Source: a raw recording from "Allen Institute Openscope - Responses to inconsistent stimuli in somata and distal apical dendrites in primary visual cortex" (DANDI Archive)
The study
Mice were habituated to repeating visual sequences, then shown occasional inconsistent events over several sessions during two-photon imaging of pyramidal neurons in primary visual cortex. Each mouse was imaged in one of four planes: cell bodies or distal apical dendrites of layer 2/3 or layer 5. The authors ask how each responds to pattern violations and how this changes with experience.

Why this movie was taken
It is one recording of many, not chosen for what it shows. Awake, head-fixed female mouse 411400 (Rbp4-Cre_KL100;Camk2a-tTA;Ai93, 90 days) on a running disc; layer 5 distal apical dendrites, 20 µm deep. GCaMP6f brightens when calcium rises. Left: fluorescence. Right: dF/F of the same field against each pixel's median in the clip, black 0% to white +63%, dim pixels damped. Gabor images A, B, C, D then grey, 0.3 s each, repeat every 1.5 s from 0.0 s; an inconsistent image replaces D at 18.9, 20.4 and 21.9 s. Recorded running velocity is 0 throughout; pupil diameter is 0.47-0.58 mm (2 s means). There are 160 frames over 47.58 s, about 0.3 s apart, each averaging 9 raw frames, so each image spans about one frame. Pixels 1.04 µm; motion-corrected by the authors; lightly smoothed; single plane.

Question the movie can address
Does dendritic calcium change during the clip, where and when, and is any change related to the regular or inconsistent images?

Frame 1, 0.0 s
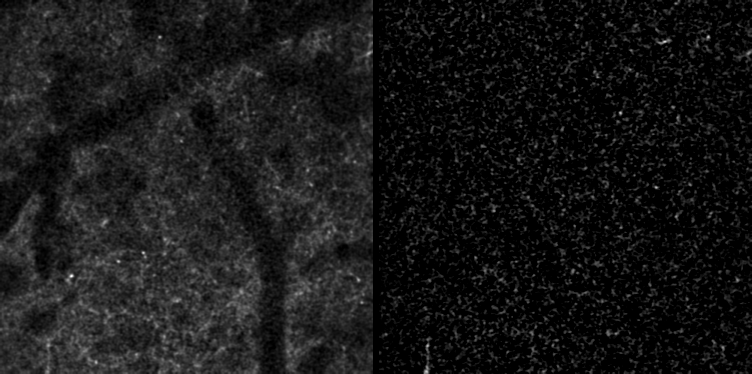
Layer 5 pyramidal neurons send apical dendrites up to layer 1, and at 20 µm deep we are looking at their tufts, far from the cell bodies. GCaMP6f fills these fine branches, giving the mesh of thin processes and bright puncta, some perhaps spines or branches crossing the plane. Branching blood vessels contain no indicator and run through the mesh as dark bands.

From other work, tufts receive feedback from higher cortical areas and thalamus, while the basal dendrites receive more of the feedforward drive. Calcium enters a tuft through NMDA receptors and voltage-gated channels, during local dendritic spikes or when somatic spikes propagate back up, so a signal may fill one branch or many. The experiment asks whether an image that breaks the learned A-B-C-D sequence alters this activity.

At the first image A, the mouse is awake and stationary, and most of the tuft network sits near baseline: dF/F is mainly fine, scattered speckle, probably mostly photon noise. A few segments are exceptions. One thin process at the field's edge, also visible in raw fluorescence, is raised along its length, as are short pieces across the large vessel. These calcium rises probably began before the clip, since GCaMP6f decays over hundreds of milliseconds; one frame cannot tie them to A.

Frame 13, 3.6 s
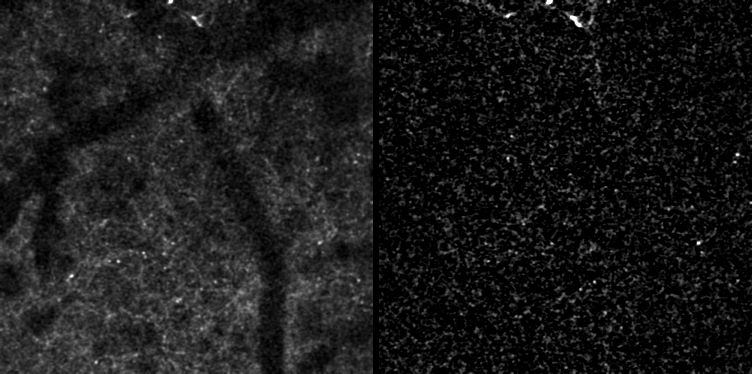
A group of tuft branches on the far side of the large vessel has switched on, the first strong dendritic event of the clip. Several separate segments, quiet at 3.0 s, start to rise at 3.3 s and brighten together by 3.6 s in both raw fluorescence and dF/F, the brightest at or above the top of the scale, with a fainter trail toward the vessel. Their shared timing suggests one neuron's branches leaving and re-entering the plane, filled by a dendritic spike or by somatic spikes propagating back, though several neurons could be involved. In mouse V1, sibling tuft branches of one layer 5 cell are nearly always active together (PMC6974354). The surrounding mesh and vessel outlines hold steady, so this is calcium rather than a change of depth.

The process active at the start was back at baseline by 0.6 s, consistent with a decaying transient. A punctum beside the vessel at 2.4 s was gone by 3.0 s, perhaps a spine or a branch seen in cross-section.

The new event begins during B and is strongest at C, yet these branches were silent at both images in the first sequence, so nothing yet ties them to either. Most of the network stays near baseline.

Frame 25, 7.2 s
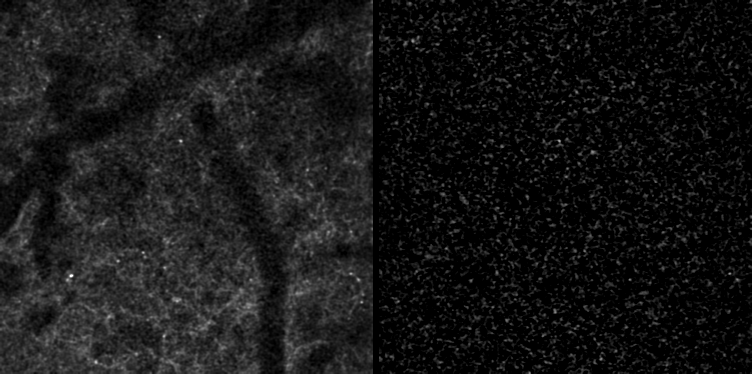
The tuft network has gone quiet again after two smaller calcium events. The branches beyond the large vessel were mostly back near baseline by 4.2 s, as expected for a brief transient rather than sustained depolarization. At that moment two thin, straight processes beside the vessels brightened along their length, one more strongly, and both had faded by 4.8 s. Because calcium rose along stretches of shaft, this was more than an isolated spine signal. The processes run roughly parallel, so they may belong to one neuron or to two that share input; a local dendritic spike and backpropagating spikes both remain possible.

At 5.1 s a different short segment lit at the field's edge beyond the large vessel, separate from the branches of 3.6 s, and was nearly gone one frame later. A punctum across the smaller vessel was raised at 5.4 and mainly 5.7 s and gone by 7.2 s, perhaps a spine or a branch crossing the plane.

The paired event fell in the grey period and the edge segment at C, but the paired processes are silent in grey at 7.2 s and the edge at C at 6.6 s. Activity remains sparse, with no visible lock to the sequence so far.

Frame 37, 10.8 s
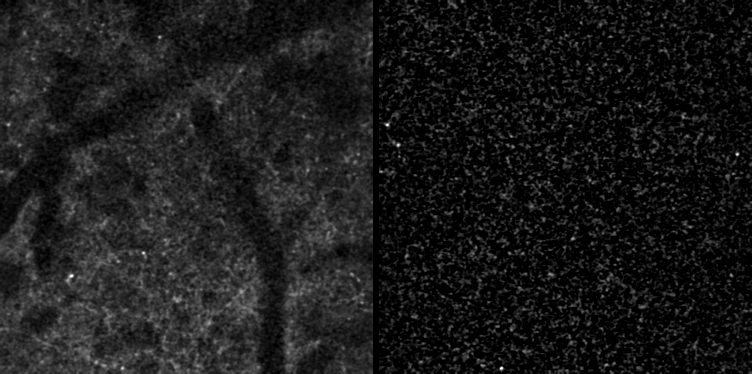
A third sparse calcium event is running through the tuft network, this time along a beaded row of puncta at the edge of the field farthest from the large vessel. These sites were quiet at 9.3 s, rose at 9.6 s, dipped at 9.9 s, were strongest and most extended at 10.2 s, and had fallen to one bright punctum by 10.8 s. Such shared changes suggest a single process weaving through the plane, its calcium raised repeatedly by dendritic or backpropagating spikes. A beaded axon is also possible, as layer 5 cells can send axon branches into layer 1.

Across the large vessel, one punctum follows much the same course: raised at 9.6 s, down at 9.9 s, raised again from 10.2 to 10.8 s. Because it dips and recovers with the row, it may be part of the same neuron, or a neighbour sharing its input, rather than an independently driven spine. New single puncta at 10.8 s are less certain, because the whole field is slightly brighter in that frame.

The row was active at C and D and into grey, so no single image explains it, and no link to the sequence can be claimed.

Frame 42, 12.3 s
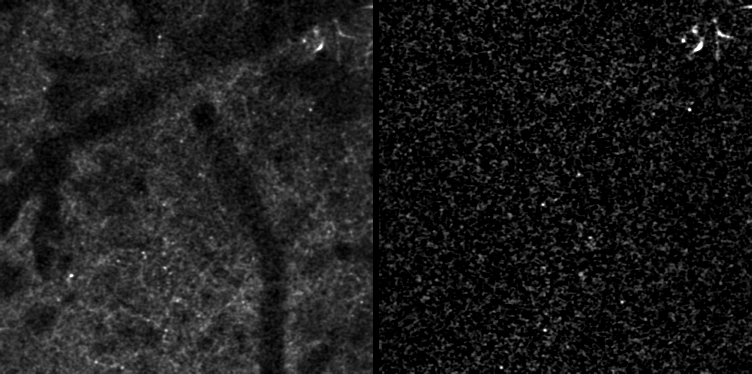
A new tuft event has switched on abruptly at the field's edge, where the large vessel runs out of view. Several clustered segments, barely above baseline at 12.0 s, reach the top of the dF/F scale by 12.3 s: a thick curved piece, neighbouring puncta and a thin forked process, all bright in raw fluorescence. Simultaneous filling of a branch point and its neighbours suggests a strong shared event, probably a dendritic spike or a backpropagating burst in one neuron, though several neurons remain possible. The rest of the mesh keeps its pattern, so the cluster lit because its calcium rose, not because new tissue came into the plane.

Earlier, a short curved segment beyond the large vessel rose by 11.4 s, strengthened at 11.7 s and vanished by 12.0 s. The beaded row and the punctum across the large vessel rose together once more at 12.0 s, which again hints that they share a cell or an input.

The new event falls at B, but those branches were silent at B at 10.8 s; no inconsistent image has yet been shown.

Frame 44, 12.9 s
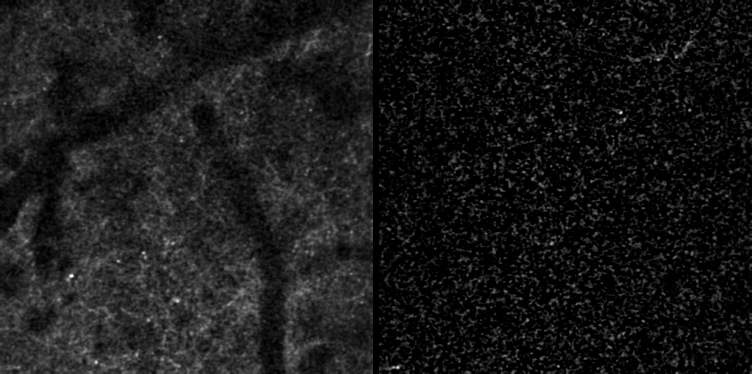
The tuft network has returned to sparse, near-baseline activity. The intense cluster at the end of the large vessel falls to about a quarter of its peak by 12.6 s, leaving a weak piece of the curved segment, and is lost by 12.9 s. The fall is graded over two frames in tissue whose mesh and vessels do not move, as expected when a brief burst ends, calcium is pumped out and GCaMP6f releases it. This supports a real dendritic spike or backpropagating burst.

One isolated punctum nearer the smaller vessel stayed raised at 12.6 s and faded by 12.9 s. At D, a faint strand follows the large vessel's margin and a small pair of puncta appears near the smaller vessel's tip. The strand does not retrace the bright cluster, so it is probably weak calcium in a different dendrite. Nothing here links activity to C or D.

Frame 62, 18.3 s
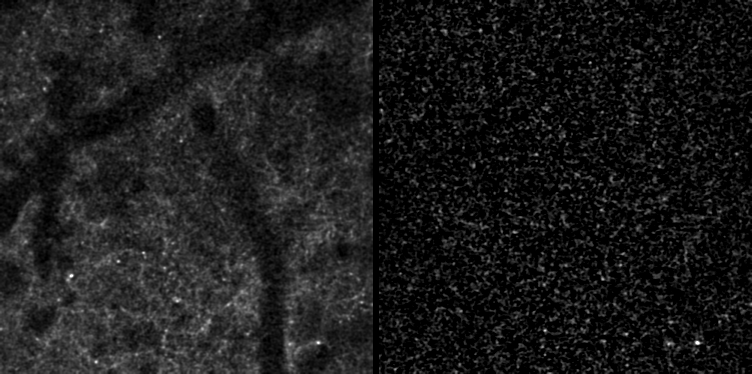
The tufts keep producing brief, sparse calcium events. The beaded row at the field's edge came back first, rising at 13.5 s, peaking at 14.1 s and fading through 14.7 s, with the punctum across the large vessel rising and falling alongside it. The same sites were active from 9.6 to 12.0 s, so one dendrite or axon is being driven in repeated bouts.

At 15.6 s one branching dendrite lit up. A forked process in the corner away from both large vessels brightened along its shaft and arms, in raw fluorescence too, fell to about a quarter by 15.9 s, and was silent at 14.7 and 16.5 s. Calcium filling a branch point and its arms suggests a local dendritic spike or backpropagating spikes rather than isolated spine input. At 16.2 s a pair of bright puncta and a thin edge process near the far end of the large vessel rose together, and only the puncta remained at 16.5 s.

The network was quiet at 17.4 s, and by 18.3 s a pair of small spots beyond the smaller vessel had risen.

These events fell at different sequence positions, all before the first inconsistent image, so this activity occurs without any violation.

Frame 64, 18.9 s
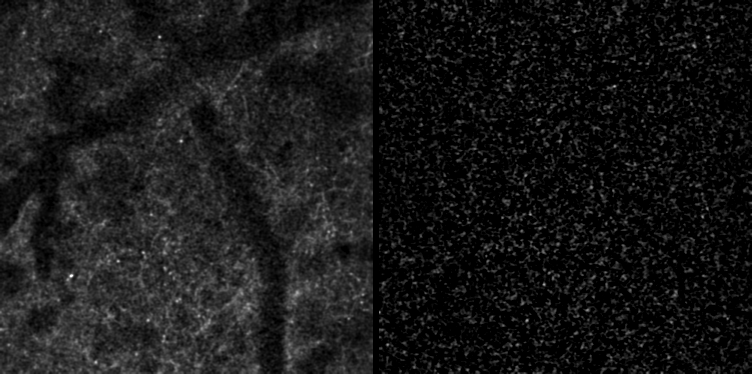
The tuft network is quiet as the first inconsistent image appears: at 18.9 s dF/F is scattered speckle across the field, with no branch or cluster raised. This does not rule out a response. The frame averages only about the first 0.3 s of the violation, and GCaMP6f lags the underlying calcium rise, so the next few frames matter more.

Just before, at C, a small cluster of puncta between the two vessels and one punctum beyond the smaller vessel were raised at 18.6 s, and most had fallen below view by 18.9 s. They could be spines or branch cross-sections with brief calcium rises, though single puncta this small are close to the noise. The surrounding mesh keeps the same pattern through these frames, so movement is not needed to explain them.

The spots at 18.3 s had faded by 18.6 s, again a short-lived local signal.

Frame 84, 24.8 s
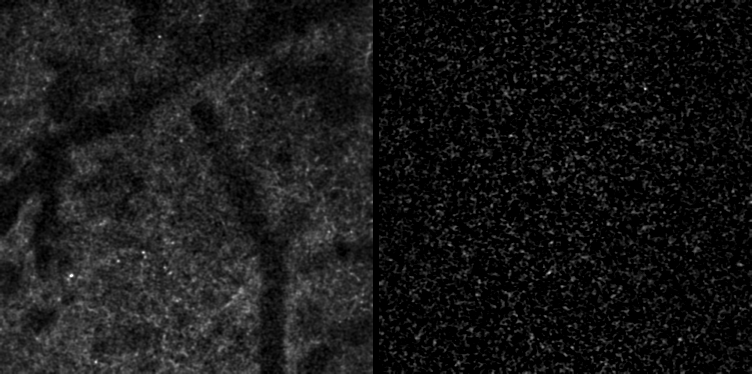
The tufts stay unusually quiet through the three inconsistent images, with no broad calcium event. The violations begin at 18.9, 20.4 and 21.9 s, and in most frames that follow each one only scattered puncta rise. The one clear exception is at 21.2 s, about 0.8 s after the second violation, when a short process at the field's edge and a small piece beyond the smaller vessel's tip light for a single frame. At 23.6 s, 1.7 s after the third, a faint curved branch does the same at the edge. Neither recurs after another violation, so they look like the sparse activity seen before. A large, synchronous tuft response is therefore unlikely, although a weak one in a few branches cannot be excluded.

One punctum beyond the smaller vessel's tip is raised from 20.3 to 21.8 s and again near 24.2 s. A punctum on the vessel's near side is brighter from 18.6 to 20.0 s and at 22.4-22.7 s, roughly when the first is dim. The rest of the mesh is stable, so they are probably two separate spines or branch pieces with their own slow calcium changes; the alternation rests on very few cycles.

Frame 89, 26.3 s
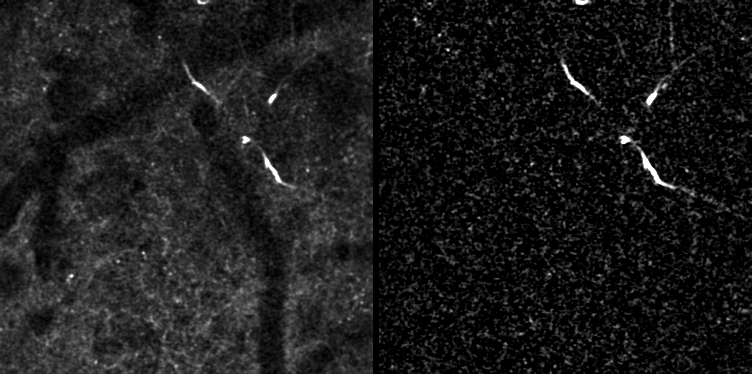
Two groups of tuft branches around the tip of the smaller vessel have filled with calcium in quick succession, giving the strongest signal of the clip so far. The network was still quiet at 25.7 s. At 26.0 s several thin segments there and one at the field's edge rose together. By 26.3 s most of these were already back near baseline, while a second set of thick shafts, only weakly raised before, had saturated with fainter continuations, also bright in raw fluorescence.

The thick shafts point toward a common area beside the vessel tip, so they probably belong to one neuron's tuft, filled by a dendritic spike or backpropagating burst. In mouse V1, sibling branches of a layer 5 tuft usually rise and fall together (PMC6974354), so branches that fade as others peak more likely belong to another neuron, perhaps sharing its input. Across the large vessel, a curved piece at the edge, already seen at 11.7 s, stays bright in both frames. The mesh and vessels do not change, so the exchange is not one plane replacing another.

The activity began around B and C and was strongest across C and D, about 4 s after the last violation. These branches were silent at C at 24.8 s, so spontaneous activity remains plausible.

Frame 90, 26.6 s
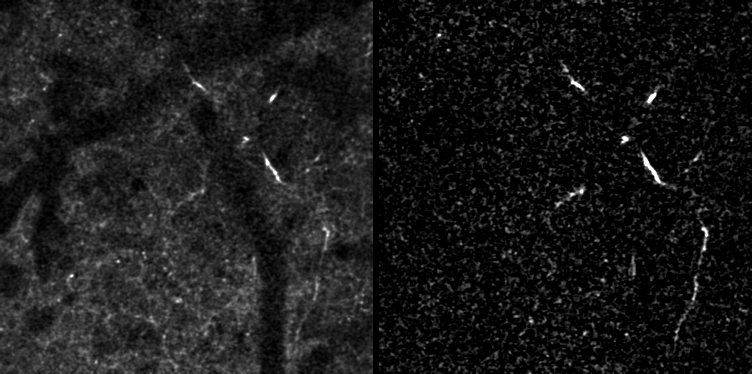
The calcium event around the smaller vessel's tip is receding from its thick shafts while other processes brighten. At 26.6 s the shafts keep about half of their extra fluorescence; their cores are still saturated but shorter and thinner, and the faint continuations and the edge piece beyond the large vessel are mostly lost. Meanwhile a long, thin, beaded process has appeared beyond the vessel, running roughly alongside it, and a shorter branched piece has appeared between the two vessels; both show in raw fluorescence.

The new segments were at background at 26.3 s, when the shafts were at their peak. The surrounding mesh and vessels are unchanged, so they were probably not uncovered by movement but activated about 0.3 s later. Because branches of one tuft would be expected to peak together, they more likely belong to one or more other neurons recruited in turn than to calcium spreading along a dendrite. A late local spike in the same tuft remains possible.

The frame spans a regular D and the start of grey; one occurrence cannot link the event to either.

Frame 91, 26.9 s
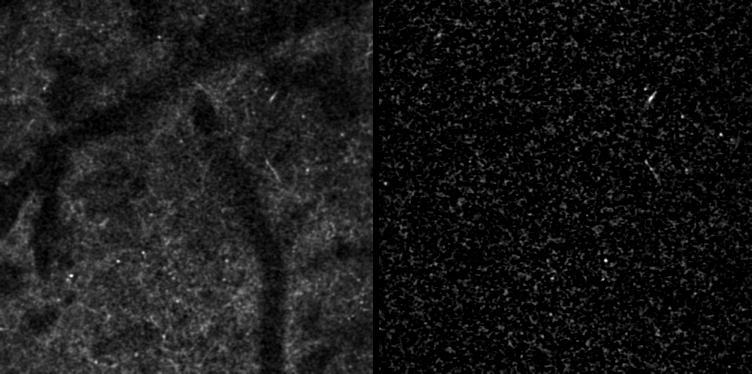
The tuft events around the smaller vessel's tip have almost entirely ended within one frame. The thickest shaft, saturated at 26.6 s, is now a thin, faint, broken line in the same place, and the short segment across from the tip is smaller and dimmer. These two remnants still show in raw fluorescence, as expected while calcium is pumped out and GCaMP6f releases it. The other segments, including the long beaded process and the branched piece between the vessels, have returned to the background.

The shafts had kept about half their extra fluorescence from 26.3 to 26.6 s, but keep only about a sixth of that now. The tissue pattern is unchanged, so the steeper second step is probably biological: spiking may have continued into the earlier frame and then stopped, and GCaMP6f reports low calcium poorly, which makes the end of a transient look abrupt. The beaded process lasted a single frame, so its drive must have been brief, perhaps only one or a few spikes.

The fall comes in grey, but its timing probably reflects the end of the burst rather than the image ending. One isolated punctum remains uncertain.

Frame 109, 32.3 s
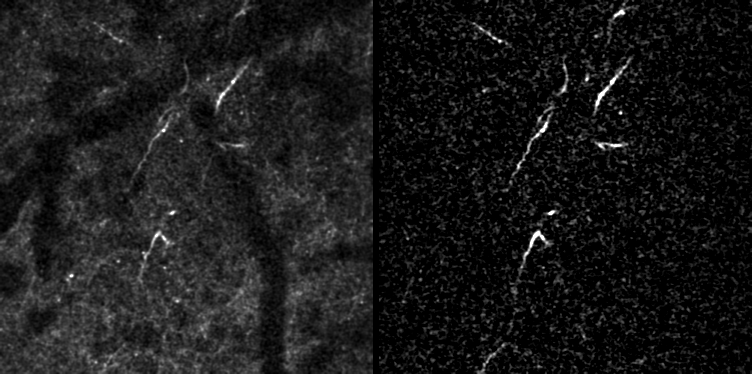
The tufts have just produced their most extensive calcium event so far, spread over more branches than the one at 26.3 s. All these branches were quiet up to 32.0 s. At 32.3 s, long shafts cross the large vessel and descend between the vessels, with a hooked piece farther on, a short branch beside the smaller vessel's tip and faint strands at the field's edges. Two of the shafts are the pair that lit faintly at 4.2 s, so the same dendrites are active again, now with many partners. Such broad shared activation suggests one neuron's tuft, probably filled by a tuft calcium spike or a backpropagating burst, though several neurons could be involved. The mesh and vessels hold their pattern, so the shafts brightened in place.

Before this, activity was sparse. A thin process near one end of the large vessel lit along its length at 27.5 s, dimmed at 27.8 s and was gone by 28.1 s, and a few short segments appeared at 30.5 s. The punctum beyond the smaller vessel's tip stayed raised for about 3 s from 27.2 s, far longer than any branch.

The new event straddles a regular C and D, about 10 s after the last violation. The same branches were silent at C at 27.8 s, so spontaneous or internally driven activity is likelier than a violation response.

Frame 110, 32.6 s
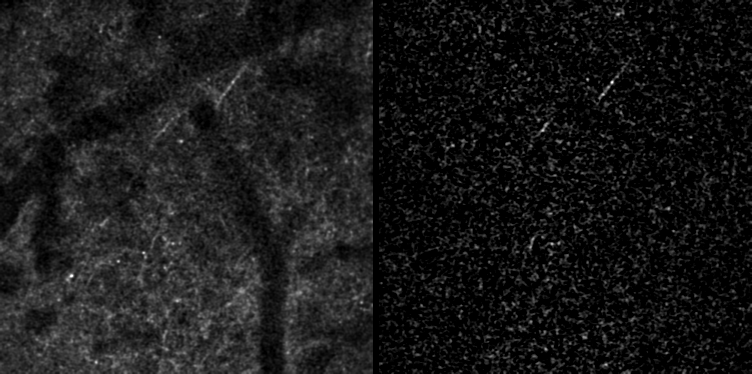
The widespread tuft signal has collapsed within one frame, leaving only traces. The straight shaft across the large vessel persists as a thin, beaded line, the long shaft as a short piece, and the hooked process as a faint fragment. The short branch beside the smaller vessel's tip and the strands at the field's edges are lost. The remnants lie exactly where the brightest segments were, and the two straighter ones still show in raw fluorescence, as expected if calcium is being cleared.

About a fifth of the extra fluorescence remains after 0.3 s. That is faster than the roughly 0.28 s half-time implied for GCaMP6f after five-spike bursts in hippocampal dendrites (PMC5138832), but close to what the cluster of 12.3 s and the forked dendrite of 15.6 s did in this same field. With the mesh and vessels unmoved, the simplest reading is a short event early in the previous frame, perhaps a few spikes or one brief dendritic spike, rather than a sustained plateau that would have kept calcium high.

The loss falls across a regular D and grey, which need not be its cause.

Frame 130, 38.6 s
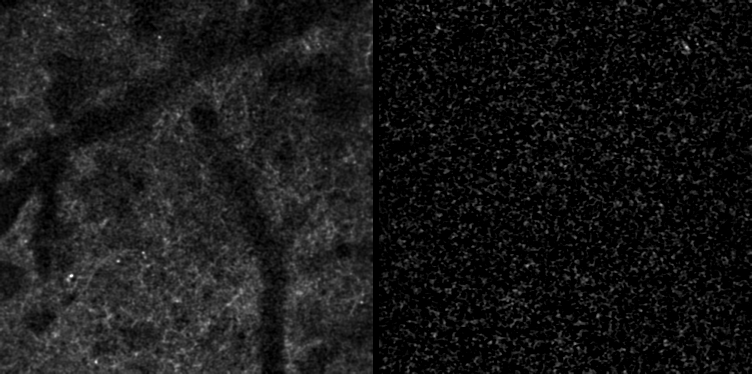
The tufts have fallen back to sparse activity, after one more strong event. The last remnants of the 32.3 s signal were gone by 33.5 s, as expected once calcium is cleared. By then two short segments at the field's edge beyond the large vessel had brightened strongly, in raw fluorescence too. They peaked at 33.8 s with a faint trail toward the vessel, halved by 34.1 s and were gone by 34.7 s. They lie on the same branches that lit at 3.6 s, with the same partners, so the same tuft, or the same small group of tufts, has fired again 30 s later. The puncta raised between the vessels at the same time are weaker evidence.

At 35.6 s several thin processes rose faintly, including one between the vessels and a curved one beside the smaller vessel. They were absent at 36.5 s and probably reflect weak dendritic calcium. Only scattered puncta followed.

By 38.6 s the network is near baseline except for a short segment near the far end of the large vessel. Both 35.6 and 38.6 s fall late in a regular D, yet the earlier processes did not return, so D does not reliably drive them.

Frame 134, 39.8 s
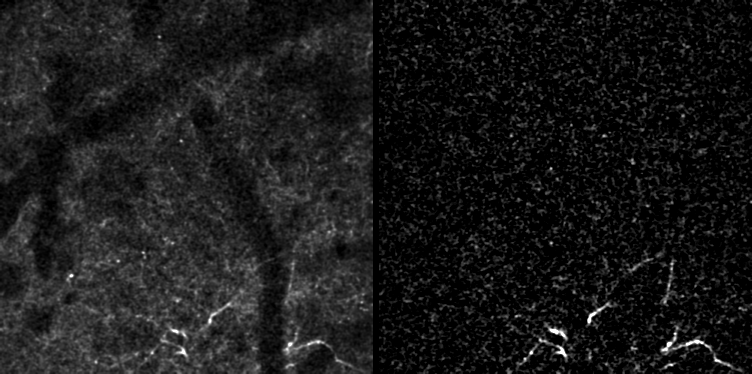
The tufts have produced two separate calcium events. First, the short segment near the far end of the large vessel, already raised at 38.6 s, brightened into a strong cluster at 38.9 s, shrank at 39.2 s and was almost gone by 39.5 s. This graded rise and fall fits a dendritic transient, with calcium being cleared and GCaMP6f decaying. The cluster lies close to the one of 12.3 s but mostly on different branches, so neighbouring dendrites of different cells probably interleave there.

Then, at 39.8 s, many branches light up together on both sides of the other long vessel, where it leaves the field; all were quiet at 39.5 s. The thickest are saturated and bright in raw fluorescence. Two thinner processes, one crossing over the vessel, converge beside it, so they probably belong to one tuft filled by a dendritic spike or backpropagating burst, though several neurons are possible. The rest of the mesh and the vessels hold still, so these branches brightened in place.

The second event falls across the regular C-to-D change, but these branches were silent at D at 38.6 s, so no link to the sequence follows.

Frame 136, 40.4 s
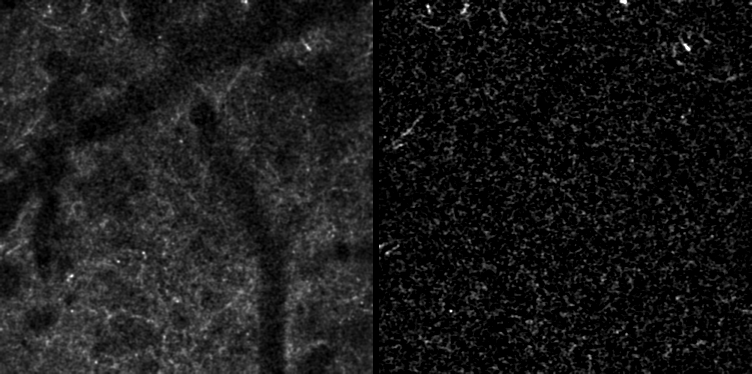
The tuft event beside the long vessel is decaying as a calcium transient should. At 40.1 s the same branches are still lit in the same positions, but thinner and dimmer, with about half of their extra fluorescence. The faint process crossing the vessel is already lost, while the thickest pieces persist longest in dF/F and raw fluorescence. By 40.4 s every branch is gone. The mesh and vessels stay put throughout, so both steps reflect calcium clearance and GCaMP6f decay after a shared dendritic spike or backpropagating burst. The slower first step, compared with the collapse after 32.3 s, suggests that spiking began later or lasted longer within its frame.

Across the large vessel, a process at the field's edge brightened at 40.1 s and was fading at 40.4 s, a separate calcium event. At 40.4 s the cluster near the far end of the large vessel lights again, on the branches that lit at 38.9 s, so that dendrite has fired twice within 1.5 s. Other edge puncta and faint strands are weak.

The decay spans regular D into grey, without showing that either image drove it.

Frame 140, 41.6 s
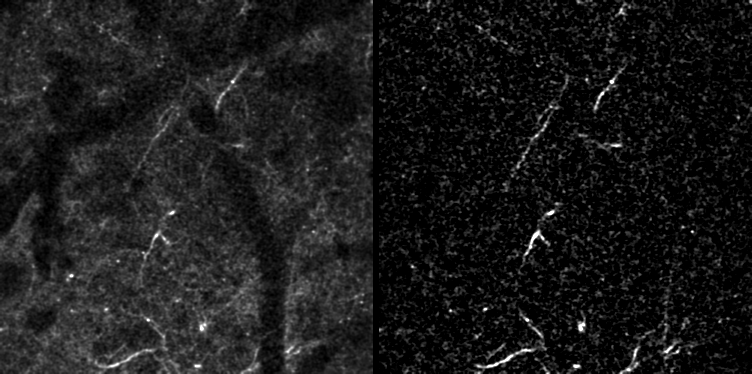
A broad set of tuft branches has switched on within one frame. The edge segments seen at 40.4 s were mostly gone by 40.7 s. At 41.0 and 41.3 s the curved piece at the edge beyond the large vessel was strongly lit, as it had been at 11.7 and 26.0 s, with isolated puncta between the vessels. At 41.6 s long, straight shafts lie along and beside the large vessel, a forked, hooked process fills between the vessels, and segments light along the opposite edge and beside the other long vessel where it leaves the field. All show in raw fluorescence.

The upper part of this pattern repeats the 32.3 s event: most of its lit shafts coincide with those, and two had also lit at 4.2 s. The same tuft, or the same few tufts, has therefore been filled again by a dendritic spike or backpropagating burst, in tissue whose mesh and vessels have not moved. The branches near the other long vessel were silent at 32.3 s and are mostly not those of 39.8 s, so at least one further neuron has probably joined.

The event falls across late D and grey, but the network was near baseline at that point at 38.6 s, and the last violation was about 20 s ago.

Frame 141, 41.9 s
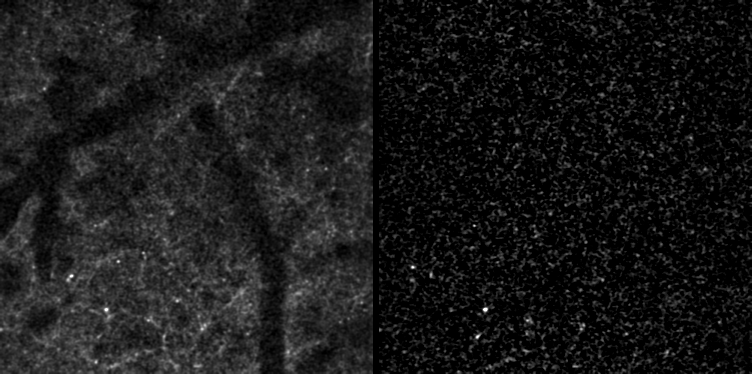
The tuft signal has vanished almost completely within one frame. The long shafts, the hooked process between the vessels and the branches beside the other long vessel all fall to, or close to, background. About a fifth of their extra fluorescence is left, the same fraction as one frame after the 32.3 s event on many of the same shafts. The mesh and vessels keep their pattern, so this is the end of a calcium transient rather than a change of plane: a brief burst, followed by calcium extrusion and GCaMP6f decay. The slower fade at 40.1 s probably reflects a burst that lasted longer or began later in its frame.

One punctum between the vessels, already raised from 41.3 s, brightens further while the shafts go dark. It could be a spine or small branch with its own raised calcium. The loss falls in grey, but the end of the burst is the likelier cause.

